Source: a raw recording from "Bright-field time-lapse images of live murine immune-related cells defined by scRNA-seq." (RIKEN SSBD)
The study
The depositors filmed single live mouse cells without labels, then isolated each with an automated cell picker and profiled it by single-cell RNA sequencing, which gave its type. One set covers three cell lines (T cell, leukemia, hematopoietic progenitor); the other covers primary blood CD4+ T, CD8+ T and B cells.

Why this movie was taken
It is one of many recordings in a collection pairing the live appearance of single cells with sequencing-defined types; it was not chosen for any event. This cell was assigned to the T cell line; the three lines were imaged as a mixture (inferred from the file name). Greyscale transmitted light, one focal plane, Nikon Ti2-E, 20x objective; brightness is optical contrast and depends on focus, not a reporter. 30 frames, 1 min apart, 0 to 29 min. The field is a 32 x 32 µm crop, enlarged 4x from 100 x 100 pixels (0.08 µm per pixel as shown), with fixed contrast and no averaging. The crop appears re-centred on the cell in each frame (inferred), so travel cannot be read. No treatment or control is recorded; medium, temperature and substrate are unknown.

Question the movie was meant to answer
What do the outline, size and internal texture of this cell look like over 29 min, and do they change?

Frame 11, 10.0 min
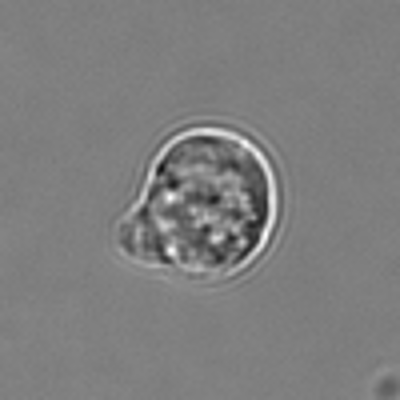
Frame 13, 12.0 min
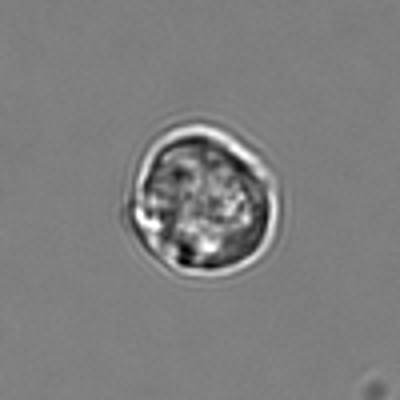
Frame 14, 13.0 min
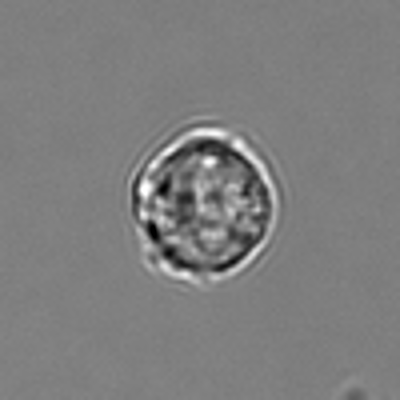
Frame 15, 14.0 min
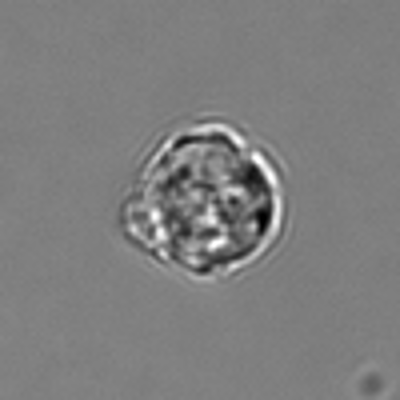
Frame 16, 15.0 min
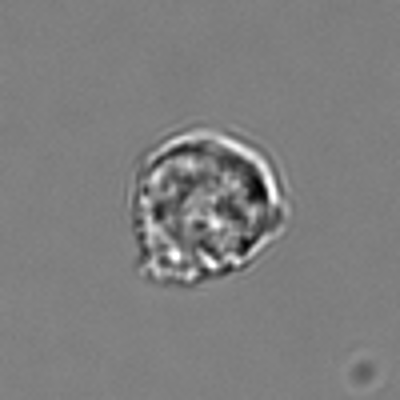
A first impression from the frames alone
A particle holds its place beside the cell for five minutes, then sweeps past just as lobing changes: possible start of cell travel. Seen: from 10 to 15 min the particle stays within about 1-2 µm of the same place relative to the cell. It then shifts by roughly 13 µm (15 to 16 min) and 16 µm (16 to 17 min) in a similar direction, and a faint smudge at the far corner at 18 min may be the same particle leaving. The sweep coincides with the fourth lobe's loss, the basal lobe and the rounding at 17-18 min. The notes only excluded shed material. Known: a free micrometre-sized particle in medium should wander several µm per minute, so near-stationarity suggests something settled, stuck or sharing the cell's motion. Inference: if it is settled and the crop follows the cell, the cell was nearly stationary and then travelled away from its lobe flank at about 13-16 µm/min, within reach of fast T cells. Release of the particle, medium flow, stage movement or dust on the optics with a moving crop are alternatives. Distances are eye estimates.

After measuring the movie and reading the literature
Hidden cell journey revealed by stationary specks
In one movie, a speck that seems to sweep past a T-line cell is itself still: the cell moved about 263 µm nearly straight across the camera view in 29 minutes, with one five-minute stop, and whether it crawled or was carried is undecided.

What moved the cell could not be tested: that needs neighbours or free particles in the uncropped field. What follows is one cell and one stop.

The first reader saw a dark speck hold its place beside a T-line cell for five minutes, then sweep past, and asked whether the cell had begun to travel. The sighting is right: a hold within about 1.5 µm from 10 to 15 min, then shifts of 12.9 and 16.0 µm.

The crop follows the cell, so the speck alone cannot say which moved. The empty background can. Its texture aligns between consecutive frames and two-step alignments agree in 25 of 25 testable pairs. With the specks masked out the path is unchanged, and 24 of 29 steps beat every wrong-movie control; five do not. In that frame the speck stays within 0.7 µm in 8 of 8 frames. So the cell moved relative to the background. It was already travelling from the start, stopped from 10 to 15 min, and went on with nearly the same heading: 263 µm net, straightness 0.97. The sweep ends a stop; it does not start travel. The smudge at 18 min is not the speck.

Re-centred cropping produced the apparent sweep of the speck. Cropping cannot by itself produce the background shift, since the frames carry their own fixed texture; no averaging was applied. But part of that texture is pixel-sharp and belongs to the camera, so motion is shown relative to the camera, and sample motion is not excluded (about 15%).

I lean to passive carriage, now only about 50%: a straight path, a nearly round outline at speed, and an unchanged heading. Measurements against it: 3 of 3 other T-line cells, one on the same plate, moved only 1-4 µm, and the lobe pointed rearward in 10 of 10 steps before the stop, though 7 of 14 after. My earlier rolling argument from texture does not hold: no correlation with speed, and the stopped-moving difference depends on four steps. Crawling keeps about 35%; the speed matches T cells moving toward a chemokine in PMC2845813. The 1 of 1 drifting progenitor headed broadly alike, which may be chance.

The record reports no travel and no paper was found. Image registration to remove drift is known (PMC11355451). What is new is small: in the 6 of 6 movies tried, background texture allowed a path to be estimated from cell-centred crops, although the record infers that travel cannot be read from position.

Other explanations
1) Active crawling, resuming after a pause (about 35%). For: speed fits T cells (13-15 µm/min toward SDF-1, PMC2845813); 3 of 3 other T-line cells static; lobe rearward in 10 of 10 steps before the stop. Against: straightness 0.97 with no recorded gradient, a nearly round shape at high speed, lobe rearward in only 7 of 14 steps after the stop.
2) Stage or sample motion, with specks and texture on the optics or camera (about 15%). For: a pixel-sharp component (r about 0.05 at the peak, about 0 at ±1 px) shows that part of the fixed frame is the camera, so the specks may be dust. Against: the same-plate cell shows 1.3 µm net, but simultaneous recording is only inferred. Camera and sample texture could not be separated: only 15 of 29 fine-band steps were clear, and one clear step (frames 10 to 11) disagreed with the coarser texture by (2.1, 3.6) px.
3) Particle released or swept by flow past a still cell: excluded against the background frame, unless particle, second speck and texture all moved together, which is rival 2.
4) Particle shed by the cell at 15-16 min: not supported; it stayed in one background position throughout.

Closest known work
PMC2845813 (opened at passages), nearest for the motion: primary mouse T cells migrate at 13-15 µm/min toward SDF-1. Same: speed range. Different: a chemokine gradient, 5-s sampling, about 10 min, primary cells.
PMC11355451 (opened at passages), nearest for the method: registers bright-field time-lapse frames to remove stage drift and jitter. Same: separating cell motion from field motion by the scene. Different: whole fields, not a path recovered from cell-centred crops. What is left as new is only that recovery for this dataset, and this one cell's path.
PMC6527389 (opened at passages): CD4+ T cells migrate upstream or downstream under imposed shear on ICAM-1 or VCAM-1; here no flow is recorded.
PMC2808253 (not opened, abstract): T cells with disrupted microtubules lack a stable uropod and move by blebbing with reduced persistence; here the path is nearly straight and no drug is recorded.
PMC11520405 (not opened, abstract): cites immune-cell velocities above 10 µm/min.

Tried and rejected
Matching background textures across movies to show that they belong to the camera: no match clearly above chance (scores about 16-21 against 14-21 for the 99.99th percentile; odd/even control 123); a small-overlap control was off by (1, 3) px. Separating camera from sample texture by sub-pixel shifts: unreliable, jitter not convincingly shared between movies. Rolling from texture loss: not supported. In-plane rotation: matches too weak. Lobe loss as the trigger of motion: not supported, lobes occur in moving and stopped periods; one cell and one stop cannot test it. Frame 17 outline values may include the adjacent particle. A darkest-point pick missed the particle in frame 17 because the near-cell area was masked; replaced by a centroid.

